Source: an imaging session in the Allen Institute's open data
# In a resting mouse, V1's VIP interneurons favour unbroken horizontal flow, and a small moving disc halves their response

VIP interneurons in mouse primary visual cortex (V1) are known for preferring small or faint stimuli and for falling silent when a strong pattern fills the screen. In this mouse, full-screen gratings did silence them, so thoroughly that even running barely roused them. Yet a full screen of moving dots, appearing out of darkness, excited every V1 VIP cell recorded. The cells responded best when all the dots streamed horizontally together. While the mouse stood still, a small central disc of dots moving another way, which did almost nothing by itself, cut that response by more than half.

VIP cells in three neighbouring areas, recorded at the same moments, behaved differently. They shared V1's running signal, but they responded weakly to the dots, were not clearly suppressed by the disc, and kept their running signal when gratings were on the screen. One cell class thus followed different visual rules at different sites in the same cortex, although those sites also faced different parts of the screen.

## The cells and the experiment

VIP cells are inhibitory neurons, named for the vasoactive intestinal peptide they make, and are concentrated in the upper cortical layers. Earlier work shows that they inhibit somatostatin interneurons, which in turn inhibit pyramidal cells. Active VIP cells can therefore release the local circuit from inhibition. Somatostatin cells inhibit VIP cells back, so the two classes compete. Running recruits VIP cells (Fu et al., 2014), whereas large high-contrast gratings favour somatostatin cells and suppress VIP cells (Millman et al., 2020).

The animal was a five-month-old male whose VIP cells expressed the calcium indicator GCaMP6f. It watched a screen with its head fixed, free to run and with no task. Two-photon imaging for 69 minutes covered two depths, between about 120 and 220 µm, in each of four areas: V1 and the anteromedial (AM), anterolateral (AL) and rostrolateral (RL) visual areas. Counting cells seen at both depths only once, there were 139 active cells: 34 in V1, 28 in AM, 37 in AL and 40 in RL.

The mouse first saw small grating patches at many positions, then two minutes each of full-field gratings, grey screen and black screen. Then came 2,024 one-second presentations of moving dots on a dark background, half a second apart. The dots filled the screen, or filled only a central disc covering roughly 2% of it, or filled both, with disc and field moving in different directions. Coherence, the share of dots moving together, was 0, 60 or 100%.

The patches showed that the V1 cells faced the screen centre, where the disc appeared. The AM and AL cells faced one side, and the RL cells had no clear shared position. Differences between areas may therefore partly reflect where each site was looking.

Activity is given as the percentage change in a cell's fluorescence (ΔF/F). A response is the rise from just before a stimulus to its last 0.6 seconds or so. Response sizes come from the 77% of trials in which the mouse stood still, unless stated otherwise. All measurements are from this one session, and the mechanisms offered are interpretations.

## Coherent dots drive the whole V1 population

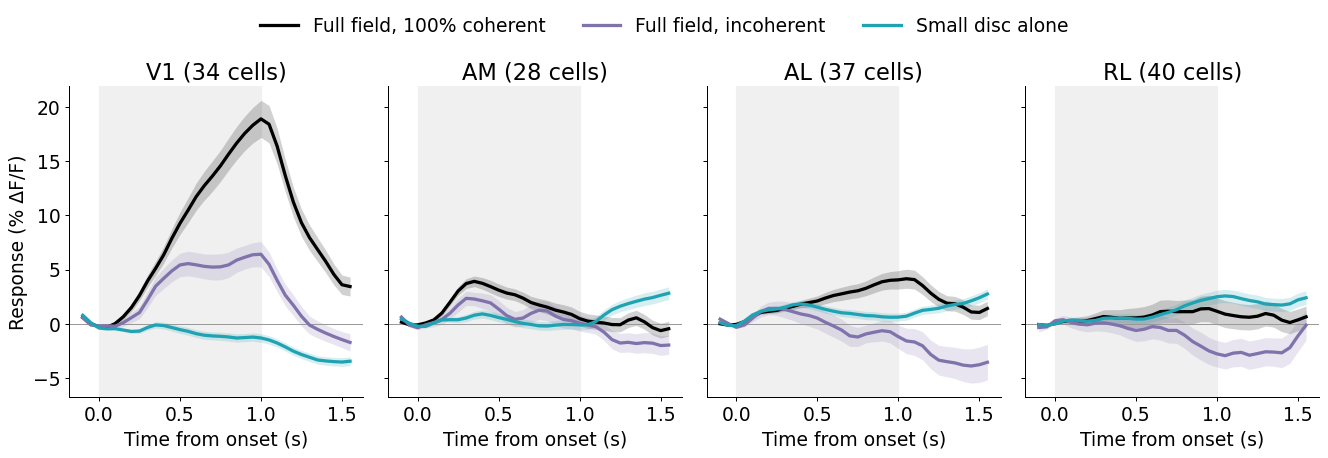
*Average responses in each area. The grey block marks the stimulus, and the bands show the standard error across trials.*

A fully coherent field of dots excited all 34 V1 cells, by 13.9% on average. It significantly excited only 10 of 28 cells in AM, 20 of 37 in AL and 5 of 40 in RL, where the average responses were 1.8%, 3.1% and 0.9%. V1 activity began to rise about 0.15 seconds after the dots appeared and began to fall within 0.1 seconds of their disappearance.

The V1 cells distinguished organised motion from mere movement. Their response grew from 5.4% with incoherent dots to 8.8% at 60% coherence and 13.9% at full coherence. The number and size of the dots were constant, so brightness cannot explain this. The advantage also grew with time. The response to incoherent dots levelled off after half a second, while the response to coherent dots doubled again, from 9% to 18%, and was still climbing when the stimulus ended. AM cells, by contrast, peaked at about 0.35 seconds, when 17 of the 28 were excited, and then faded.

Some of this excitation may be release from suppression. Between dot presentations V1 cells sat near 1%, and over the whole dot sequence they averaged only 5% at rest, far below the 18% they maintained in front of a steady black screen. At its peak, the average coherent field only brought them back to about that level. Horizontal flow carried them beyond it, to 31%.

The slow climb suggests that the cells collect input which builds up in the surrounding network, although calcium accumulation will contribute. Other work finds stronger coherent-motion responses in the excitatory cells of AL and AM than in those of V1 (Sit and Goard, 2020), so feedback is one candidate. The average size of VIP responses here did not follow that ranking.

## V1 cells prefer horizontal motion, in both directions

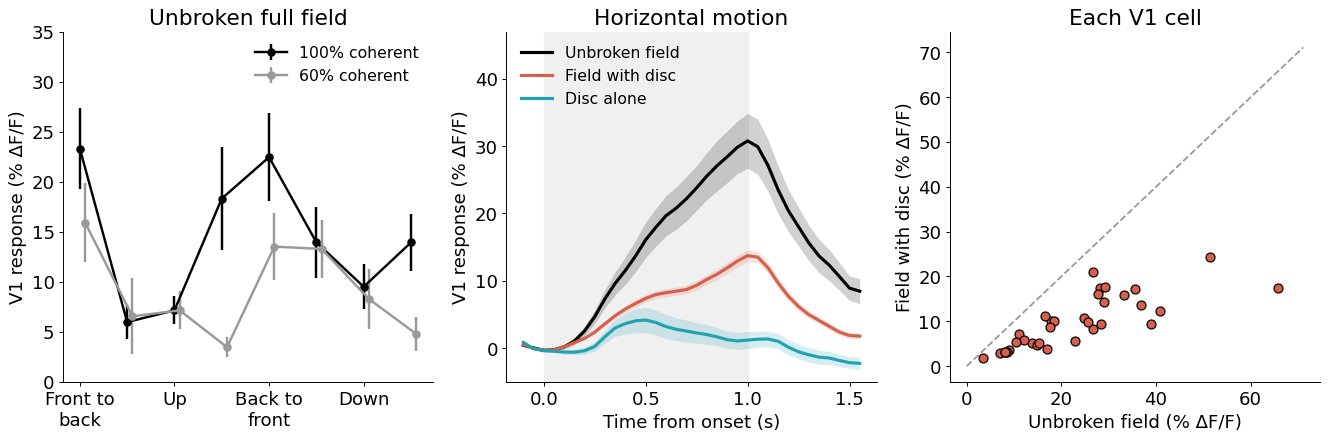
*Left: average V1 response to each direction of an unbroken field. Middle: coherent horizontal motion with and without the disc. Right: every V1 cell lies below the line of equal response.*

Front-to-back flow evoked 23.3% and back-to-front flow 22.5%, against 7.2% for upward and 9.5% for downward motion, which did little better than incoherent dots. Of eight directions, a horizontal one was best for 31 of the 34 cells. They split about evenly, with 16 favouring front-to-back and 15 the reverse. These individual leanings were real but mild. Most cells leaned the same way in both halves of the dot sequence, and on held-out trials the favoured direction gave 27% against 19% for its opposite. The diagonals were irregular, ranging from 6% to 18%.

This departs from results with faint gratings, where virtually all V1 VIP cells prefer motion at or near front-to-back, the direction produced by forward running (Millman et al., 2020). With dots, the population favoured an axis. VIP cells probably inherit this bias from excitatory neighbours that prefer one or the other horizontal direction. One guess at its use is that it covers the image motion caused by turning the head either way.

## A small disc breaks the response

The disc alone left the V1 population almost unmoved. Activity drifted down by about 1% as the previous response decayed, and even coherent horizontal motion in the disc gave only a brief rise of about 3%. The disc had not simply missed these cells' part of the visual field, because grating patches flashed at the screen centre evoked a quick extra 2.6% compared with patches elsewhere, followed by a dip of about 2%.

Set into coherent horizontal flow, the same disc reduced the response from 23.0% to 9.9%. All 34 cells responded less, at least half of them significantly on their own. The unbroken field contributed only 29 still trials, against 224 with the disc, but the effect repeated. It appeared in the first half of the dot sequence (22.4% to 10.4%), in the second half (23.4% to 9.1%) and at 60% coherence (14.6% to 7.4%). Running, pupil size and eye movements did not account for it. No cell in the other three areas showed a significant reduction.

Horizontal motion at the centre was not enough. A horizontally moving disc inside a vertical field gave only 10.0%, and a horizontal disc opposing a horizontal field gave 11.6%. The surround was never shown with an empty centre, so the disc may either have removed excitation or added inhibition.

Three results limit the effect. First, the disc did not reduce the already modest response to vertical flow (8.3% without it, 9.6% with it). Second, there was no clear reduction when the mouse was moving, with both responses near 20%. Third, greater conflict did not bring greater suppression. In horizontal flow, discs that differed from the field by 45° gave 10%, and those that differed by 135° or 180° gave 9%. The disc's own direction mattered more: at full coherence, discs heading upward left 6% and discs heading downward left 13%. No trial had a disc moving with the field, so part of the cause could be the disc's edge, where dots vanish and appear.

With gratings, V1 VIP cells respond more when centre and surround differ than when they match (Keller et al., 2020). Vertical flow gave a hint of this, with 11% for the large direction differences and 6% for the small, but the much larger advantage of unbroken horizontal flow runs against it. A plausible mechanism is that dots travelling along continuous paths recruit chains of similarly tuned excitatory cells, whose summed input lets VIP cells overcome their somatostatin rivals. The disc would cut those paths just where the recorded cells are looking. This is a guess, since neither partner cell type was recorded.

## Gratings all but abolish the running response of V1 VIP cells

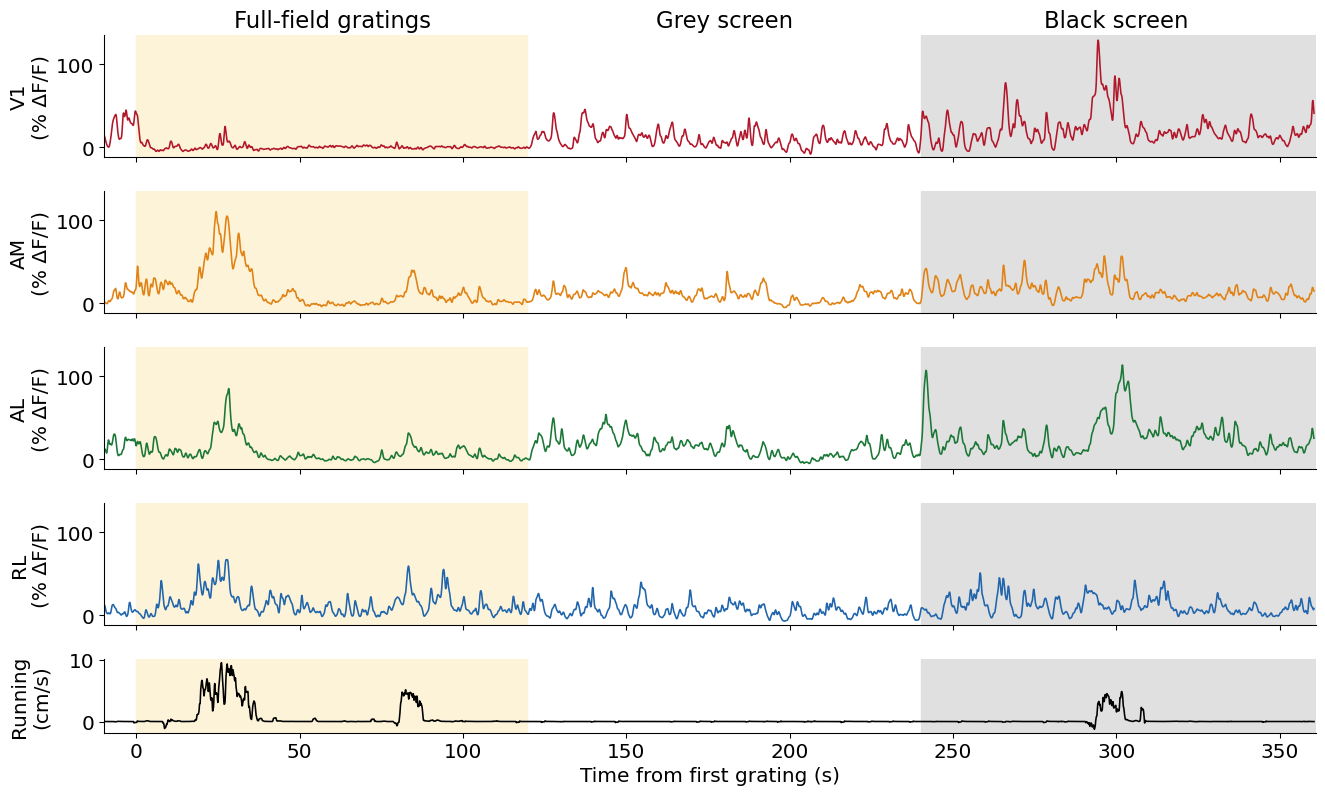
*Average activity in each area through three consecutive blocks. The two running bouts during gratings activate AM, AL and RL but barely register in V1.*

With the mouse at rest, V1 activity averaged 0.5% during the grating block and 10.6% on the grey screen that followed. The silence bridged the half-second gaps between gratings and lifted almost two seconds after the last one. AM and AL cells were partly suppressed, at 4.8% against 9.8% and 3.5% against 14.7%. RL cells were not suppressed at all.

Suppression by gratings is a standard result, but its strength here was striking. Running raised V1 activity to 64% during the small patches, 68% on the black screen and 43% during dots. During full-field gratings, running at a similar speed raised it to only 1.6%. In those same seconds AM cells reached 51%, AL cells 27% and RL cells 29%, so the running signal had clearly reached the cortex.

Only two bouts, totalling 23 seconds, fell within this block. They were nonetheless the two weakest in V1 among 38 sustained bouts in the session, and the next weakest reached 17%. The result fits a report that running boosts V1 VIP responses to small gratings but not large ones, while boosting somatostatin responses to large ones (Dipoppa et al., 2018). Somatostatin inhibition probably overrode the running input in V1. The simultaneous recording adds that this veto was local, at least for the one grating scale and speed shown.

## AM cells, and perhaps AL cells, respond when the disc disappears

When the lone disc vanished, activity rose in 17 of 28 AM cells and 15 of 37 AL cells, but in only one RL cell and no V1 cell. The rise began within about 0.2 seconds and was small, averaging 2.4% in AM and 1.4% in AL. The end of a full field instead lowered average activity in both areas.

Trials with only the disc were dim, and the pupil widened during them, but larger dilations did not bring larger rises. In AM the rise recurred on time when two disc trials came in succession, which ties it to the disc's disappearance. It weakened from 3.5% to 1.3% between the halves of the dot sequence. In AL the second rise was unclear, so slow recovery from the preceding full field remains possible there.

The disc lay away from these cells' best positions. Grating patches at one far edge of the mapped region raised AL activity by 5.9% relative to other positions, and 27 of its 37 cells responded best at that edge. Release from surround inhibition could therefore explain the rise. This is only a guess, because neither area's average activity fell appreciably below its starting level while the disc was on.

AL also reacted most when the screen turned from grey to black. With the mouse not running, its average activity reached 113% after about 1.5 seconds, and 24 of its cells exceeded any rise they had shown on the grey screen. V1 and AM peaked near 50%, and RL hardly changed. This transition happened only once, so it is an observation awaiting repetition.

## All four areas carry a stable direction signal

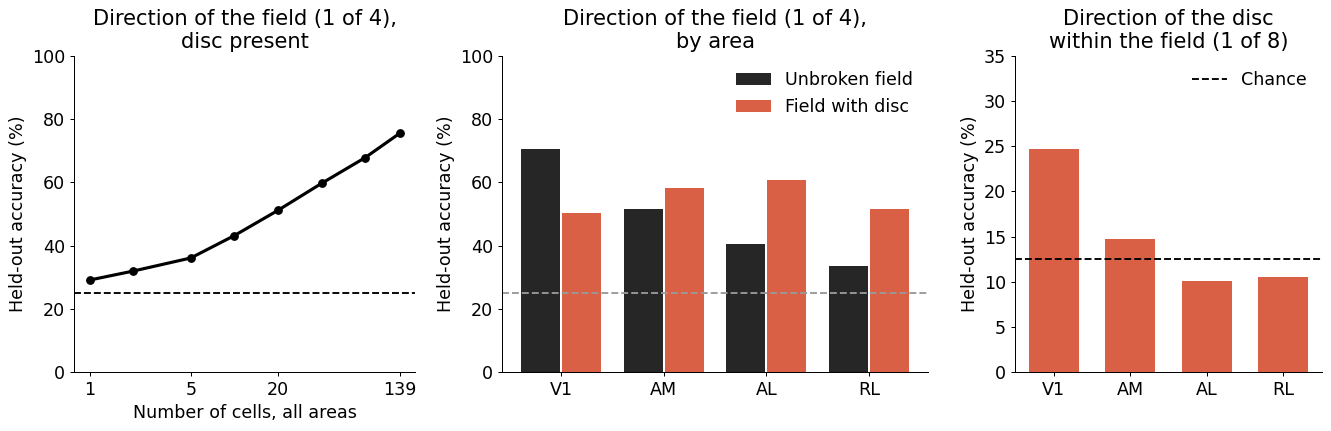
*Accuracy of reading motion direction from single fully coherent trials, whether or not the mouse moved. Dashed lines mark chance. The unbroken field had only 88 trials to learn from, against 616 with the disc.*

Small average responses concealed widespread tuning. With the disc present, 97 of the 139 cells distinguished the four main directions of the coherent field. Nearly all tuned cells in AM (24 of 25) and AL (26 of 28) preferred a horizontal direction. RL had its own bias: 15 of its 23 tuned cells preferred back-to-front motion and only one preferred front-to-back.

On these trials the direction of the field could be read from all cells 76% of the time, where chance is 25%. One cell gave 29% on average, 10 cells gave 44% and 40 cells gave 61%. At 60% coherence the whole population managed 54%. Eye movements, pupil and running together gave about 55% at full coherence, mostly because the eyes shifted with the flow. With their linear contribution removed, the cells still gave 68%.

Which area did best depended on the disc. With it present, AM and AL each reached about 60%, RL 52% and V1 50%. With the field unbroken, V1 led at about 70%, against 52% for AM, 40% for AL and 34% for RL. The disc probably masked the field's direction in V1 by covering the part of the screen its cells faced.

Accordingly, only V1 reported the direction of the embedded disc, at 25% against a chance level of 12.5%. Even V1 was near chance (14%) for the disc alone, although those trials were fewer. The other areas may have failed simply because their recorded patches faced other parts of the screen.

Preferences largely held over the 50 minutes of dots. Of 64 cells tuned in the first half, 48 kept the same best direction in the second, where each area's shared bias alone would predict 30. Agreement between interleaved trials was somewhat higher (88% against 75%), which leaves room for a little drift. Even so, a readout learned on one half scored 72–74% on the other, no worse than the 71% for interleaved trials. Stable connections from tuned excitatory neighbours would explain such consistency.

## Running reaches every area, but each keeps its own fluctuations

The mouse ran for only 9% of the session, but running was the largest influence on these cells. It activated 115 of the 139 and suppressed 12, eight of them in RL. A single cell distinguished running from stillness with 72% accuracy, and ten cells reached 91%. The change in cell bodies was about ten times that in the surrounding tissue, which argues against contamination. Running also raised V1's average response to coherent fields, most of which contained the disc, from about 11% to 27%. A wider pupil in a still mouse brought no such gain.

At rest on the grey screen, each area's cells fluctuated largely as a separate group. Pairs within an area had an average correlation of 0.24, against 0.07 for pairs in different areas. The within-area value was almost unchanged (0.22) for cells at different depths and more than 100 µm apart. The separation persisted during running, at 0.30 within areas against 0.16 between them.

The simplest account gives VIP cells two kinds of input. A widespread movement signal, probably carried in part by acetylcholine as earlier work suggests (Fu et al., 2014), reaches all four areas. Local excitation and inhibition then determine how much of it is expressed. In this mouse's V1, gratings shut the VIP cells down, unbroken horizontal flow drove them hard, and at rest a small interruption in that flow removed half the response. Whether pyramidal cells were disinhibited accordingly remains to be measured.

